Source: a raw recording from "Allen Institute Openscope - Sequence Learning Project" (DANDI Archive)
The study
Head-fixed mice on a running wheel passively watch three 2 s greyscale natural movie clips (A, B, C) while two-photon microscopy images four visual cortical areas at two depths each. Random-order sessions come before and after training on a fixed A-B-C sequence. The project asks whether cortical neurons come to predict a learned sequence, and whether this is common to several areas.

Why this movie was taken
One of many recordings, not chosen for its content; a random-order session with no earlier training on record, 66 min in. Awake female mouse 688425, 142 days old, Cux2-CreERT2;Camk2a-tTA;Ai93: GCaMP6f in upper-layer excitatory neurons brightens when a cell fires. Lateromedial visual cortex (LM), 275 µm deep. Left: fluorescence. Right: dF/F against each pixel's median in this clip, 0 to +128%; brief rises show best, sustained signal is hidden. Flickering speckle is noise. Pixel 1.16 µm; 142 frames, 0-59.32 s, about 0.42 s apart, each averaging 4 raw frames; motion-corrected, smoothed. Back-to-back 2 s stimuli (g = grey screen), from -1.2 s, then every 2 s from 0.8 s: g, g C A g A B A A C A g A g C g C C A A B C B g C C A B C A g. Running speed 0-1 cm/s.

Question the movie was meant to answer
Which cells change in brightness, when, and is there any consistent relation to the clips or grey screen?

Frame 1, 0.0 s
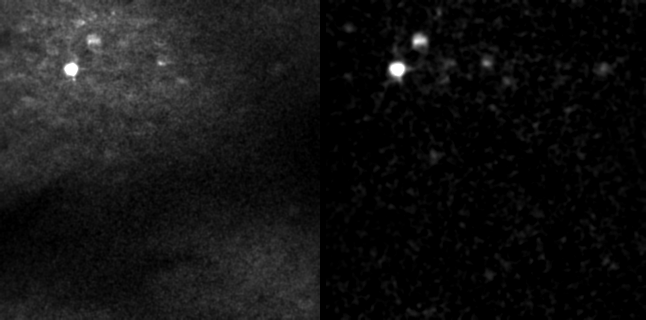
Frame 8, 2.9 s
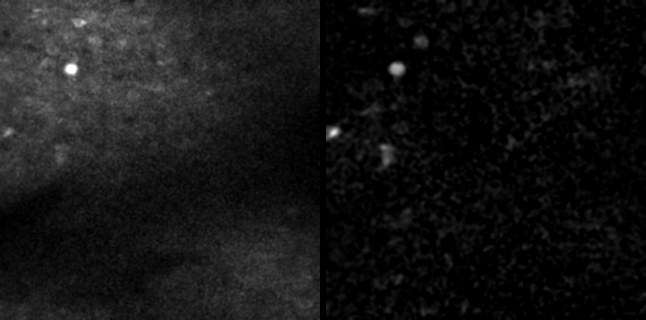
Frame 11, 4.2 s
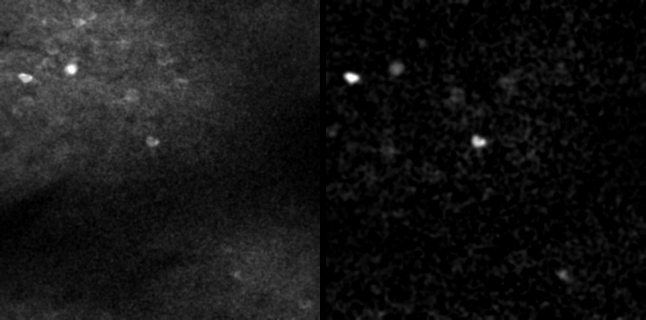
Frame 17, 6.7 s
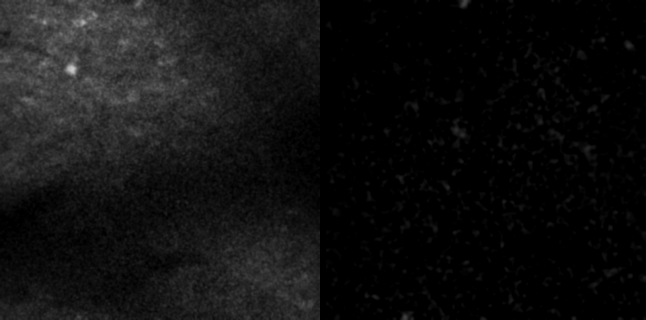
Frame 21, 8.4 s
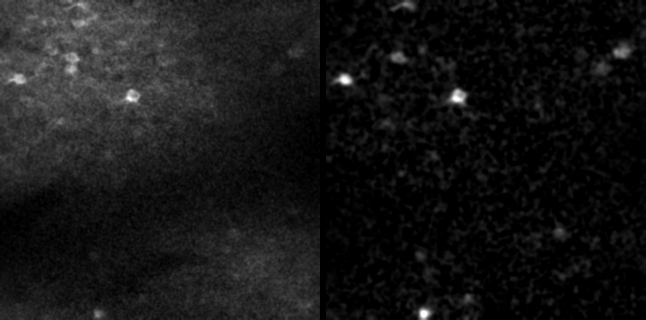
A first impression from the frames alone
The large neuron follows the clip-to-grey change, with one unexplained failure. Its fluorescence rises 0.2-0.9 s after grey replaces a clip at 20.8, 24.8, 28.8, 44.8 and 58.8 s. When grey follows grey at 0.8 s it mainly decays, with only a small rebound near 2 s. That natural control favours the change, or the clip's end, over uniform grey as such, although the earlier grey onset lies before the clip. It fails at 6.8 s. Simple refractoriness is an unlikely cause, because it burst strongly in greys starting only 4 s apart at 20.8, 24.8 and 28.8 s while still loaded with calcium. The preceding clip cannot explain it alone, since A preceded the failure and also several bursts. Off responses are known in visual cortex; a brain-state gate here is inference.

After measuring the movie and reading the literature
A neuron that fires when movies turn grey
In this one minute, one very bright nerve cell in a mouse's visual cortex brightened within a second after a movie clip gave way to a grey screen on 5 of 6 occasions and at none of 24 other stimulus changes, but what appears to be the same cell did not do so at 8 grey onsets in a recording six days later.

What speaks against a lasting 'grey' cell comes first. In rec_16015340, the same field six days later (correlation 0.83 after scaling and shift), the neuron maps within about 3 pixels of a bright round soma with a small neighbour just above. It gave no burst at 5 clip-to-grey and 3 grey-to-grey boundaries. Steps were -17 to 26 thousand flux units; the largest, 26 at 10.8 s, is 2.75 noise SD. The main movie's five bursts, clipped to the same headroom, would still be visible (94-241 for the four measurable). Identity is inferred from position, and the mouse was running and had had two training sessions.

Within this minute the observation holds. The soma is clipped, so I used flux and dendrites. Bursts followed 5 of 6 clip-to-grey changes and none of 24 other boundaries. Shifting the event times round the movie reproduced this only within 0.4 s of the true alignment. The dendrites repeat the three large bursts as separate events. Each burst began 0.2-0.9 s after grey; frames averaged over 0.42 s do not allow a finer delay, and a constant one is not shown.

The miss at 6.8 s is real in soma and apical dendrite. Other cells did respond there (7 of 110; the cell at the top edge strongly), so a silent field is not the reason. Eye position or state acting on this cell is untested, and one miss in six needs no special cause.

Two parts of the interpretation are narrowed. The grey-to-grey 'control' is one trial on a saturated soma, and its small rebound (3.5 SD) looks like a one-frame displacement. It cannot tell change from grey as such. A clip's end alone can be set aside, because clip-to-clip boundaries gave nothing.

Whether such cells are common is not settled. Label shuffling found more clip-to-grey cells than expected here and in AM of the same mouse (rec_16015288), but circular shifts matched or beat those counts in 2 of 29 and 1 of 29 cases. The other four movies were at chance. By a strict rule (5 SD at half or more of the clip-to-grey changes, none elsewhere) only this cell and a position on its own dendrite pass.

Averaging, smoothing and clipping affect timing and amplitude, but could not create the five bursts. The short excerpt limits the count.

Stimulus-off neurons without image specificity are already described in mouse visual areas (PMC12094227). What is left is a single clear LM example whose response was apparently absent six days later. Cause and mechanism are untested; full sessions with eye and pupil data would decide.

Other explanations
1) Grey as such, not the change: about 35%, not separated. The only grey-to-grey test of this cell in this movie is one trial on a saturated, decaying soma. 2) Luminance or receptive-field OFF response: about 40% as mechanism; clip luminance is not available, and frame averaging (0.42 s) hides the true delay. 3) Chance: about 3% after allowing for choice of cell (about 0.007 corrected in a check's test; fine time shifts agree). 4) Brain-state or field-wide gate for the 6.8 s miss: about 10%. 7 of 110 other cells rose at 6.8 s, within the 3-13 at the other clip-to-grey changes, and clip boundaries gave 2-12. A cell-specific or eye-position cause stays open. 5) Epileptiform events: about 3%. Few cells join; PMC5604087 reports them in 1 of 7 Cux2;Camk2a;Ai93 mice. 6) Processing artefact for the five bursts: under 2%. Averaging four raw frames and smoothing blur timing, clipping hides amplitude, and the median-based dF/F hides sustained signal, but none could place five bursts at grey onsets, and dendrites show the large ones separately. The 59 s excerpt is the real limit: it sets the count of six. 7) Calcium-loaded or unhealthy cell: about 30% as a contributing trait (slow decay; constantly bright six days later); untested.

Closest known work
Nearest: PMC12094227 (opened). Visual cortex units in Allen mice include STIM-OFF clusters, suppressed during images and active in the grey interval, in all visual areas, more in higher areas, without image specificity. Same: activity in grey whatever image came before. Differs: spikes, task, 250 ms images, population clusters. Left as new: only one calcium-imaged LM cell with movie clips, one miss, and apparent absence six days later. PMC4537103 (opened): late V1 responses hundreds of ms after a 50 ms flash, not evident after flashes over 200 ms; it mentions the well-known OFF response. PMC10849505 (opened): grey between grating sequences treated as a stimulus class in V1. PMC11933010 (opened): collicular movie responses, no clear match in the passages read. PMC5604087 (opened): epileptiform rival only. PMC9072422 (not opened): ON/OFF domains in V1.

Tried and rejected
Core intensity alone: it saturates and hides the 28.8 s burst. Halo above the soma: contaminated by a faint cell just above, lit at 8.4 s. First dendrite mask: its strongest part was another cell at the top edge. A check labels: one step out, redone in a check. A fixed delay of 0.44-0.52 s, which I first proposed: dropped, as a check shows 3 SD rises at +0.23 and +0.24 s. Field-wide failure at 6.8 s: not supported. A firm population claim: weakened. With shuffled labels 6 cells here and 7 in rec_16015288 passed against 1.0 and 1.1 expected, but with circular shifts, which keep time structure, 2 of 29 and 1 of 29 did as well (5 and 7 cells passed in that rerun). In rec_16015340, rises at 1.68 and 12.62 s vanish once the area above is excluded, but two others appear at 14.72 and 18.51 s (4.5, 4.3 SD), neither at a grey onset. The last two searches were refused, quota used.

